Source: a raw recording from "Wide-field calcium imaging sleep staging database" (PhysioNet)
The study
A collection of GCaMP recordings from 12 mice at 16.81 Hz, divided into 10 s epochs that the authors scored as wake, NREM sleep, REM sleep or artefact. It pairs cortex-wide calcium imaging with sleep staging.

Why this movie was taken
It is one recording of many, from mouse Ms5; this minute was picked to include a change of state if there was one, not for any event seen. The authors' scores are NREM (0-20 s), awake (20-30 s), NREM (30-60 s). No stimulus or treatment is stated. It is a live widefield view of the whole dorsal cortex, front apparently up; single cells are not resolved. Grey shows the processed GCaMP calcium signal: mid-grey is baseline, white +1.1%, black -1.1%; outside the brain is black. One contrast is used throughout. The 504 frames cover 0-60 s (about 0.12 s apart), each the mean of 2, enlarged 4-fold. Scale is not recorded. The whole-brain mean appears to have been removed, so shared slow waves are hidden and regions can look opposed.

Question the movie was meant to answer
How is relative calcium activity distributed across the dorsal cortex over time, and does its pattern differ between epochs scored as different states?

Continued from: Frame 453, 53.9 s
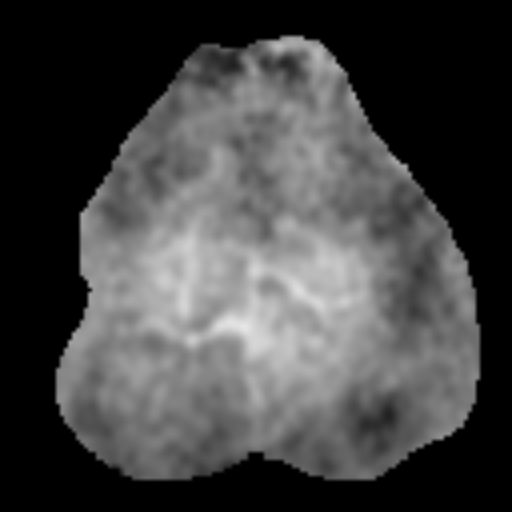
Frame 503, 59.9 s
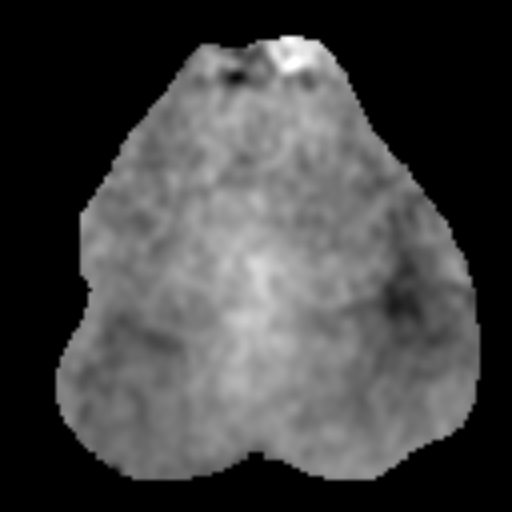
The cortex, still in scored NREM, turned its paired anterolateral low into a mainly right-sided lateral one. Left anterolateral cortex recovered by 54.9 s and stood above baseline at 55.9 s before dipping again around 58 s. Right lateral somatosensory cortex (possibly with auditory areas) fell further, to about 0.75% below baseline near 56.4 s, and its core remains low now though the area looks narrower. Left posterolateral cortex gained only a weaker low. Medial somatosensory and parietal cortex stayed raised on both sides until 58.9 s, then largely evened out.

Right lateral cortex has now been below baseline for nearly 14 s, far beyond a slow-wave down state. It probably reflects locally lowered excitability or repeated down states, though local blood volume could contribute. The right visual low lifted between 55.9 and 58.9 s, which weakens a fixed vascular explanation there. The left side branch nearly faded around 57 s while the right only dimmed, and the right lateral low persisted, so a changing shared mean alone does not explain it.

Bilateral turnover occurred in both scored states, so this minute shows no clean spatial signature of wake.

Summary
The mouse's dorsal cortex behaved as linked areas whose relative activity was repeatedly exchanged, usually in roughly mirrored form. Callosal and thalamic coupling probably explains the mirroring. About 90% of the regional change was slower than 0.5 Hz, and many lows lasted seconds, against about 0.2 s for a down state in sleeping rats (PMC6554409). The exchanges are therefore probably slow shifts in firing that span several up and down states.

In NREM (0-20 s), the balance shifted among visual, somatosensory and midline areas. At 17-19 s a midline focus gave way to separate posterolateral rises.

From about 18.7 to 23.6 s, right lateral somatosensory cortex rose strongly and subsided, with only a weak left counterpart. Medial somatosensory cortex then rose on both sides at 23.0, 25.7 and 29.8 s, increasingly strongly. After the last two, lateral areas dropped first, forming lows led by the right. The second, broader low fell in scored NREM, and by 32.4 s only the right hemisphere had recovered.

Later NREM exchanged visual and anterolateral lows (38.9-46.3 s). Right lateral cortex then stayed low from about 46 s to the end.

Because the shared mean is removed, a low does not prove silence. Around 20-34 s the side veins reversed a quarter to half a second before the sinus and brain rim, so one hidden mean cannot explain them; blood volume or movement probably contributes.

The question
Partly. The movie clearly shows the distribution: relative activity is organised in broad, often bilateral regions that reorganise within tenths of a second to seconds (14.8-18.8, 25.5-28.2, 40.6-46.3 s).

The states differ, but not cleanly. The hemispheres matched least in the wake block (mirror correlation 0.44, against 0.61-0.73 in the NREM epochs), mostly because of the right-sided focus and its aftermath at 20-25 s. That focus began before the boundary. Regional change was fastest at 25-32 s, straddling the return to NREM. In two other recordings of this mouse, mirror correlation was also somewhat higher in NREM (0.60-0.72) than in wake (0.47-0.65), with overlap. A second mouse did not show this. In another mouse study bilateral correlation was highest in NREM and lowest awake (PMC7758068).

One short wake block, 10 s scoring and hidden shared slow waves limit the comparison. Many epochs with the mean retained are needed.

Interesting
1. The right hemisphere led lateral and anterolateral somatosensory changes by about half a second (clearest at 24-36 s), whereas medial somatosensory and visual cortex changed almost together and posterolateral cortex often led on the left. Half a second is too long for callosal conduction, so local inputs or excitability probably differ. Confidence is moderate for this minute, low as a rule. Measure regional lags across mice and sessions; silence callosal input.

2. Right lateral somatosensory cortex hosted both the strongest rise (about 19-23 s) and a low of nearly 14 s (46-60 s). It may have unusually variable local excitability, a partial arousal (PMC8291975) or sensory input may have driven the rise, or blood volume may contribute. The overlap is fairly clear, the cause uncertain. Add whisker video, local electrodes and haemodynamic channels.

3. Three growing bilateral rises, about three to four seconds apart, ran from scored wake to the return of NREM, the last two ending in lateral-first collapse. This suggests drowsiness or a mixed state; repeated movement is an alternative. Confidence is moderate in the resemblance, low in the cause. Compare with simultaneous EEG, EMG and pupil size, using finer scoring and unsubtracted GCaMP.

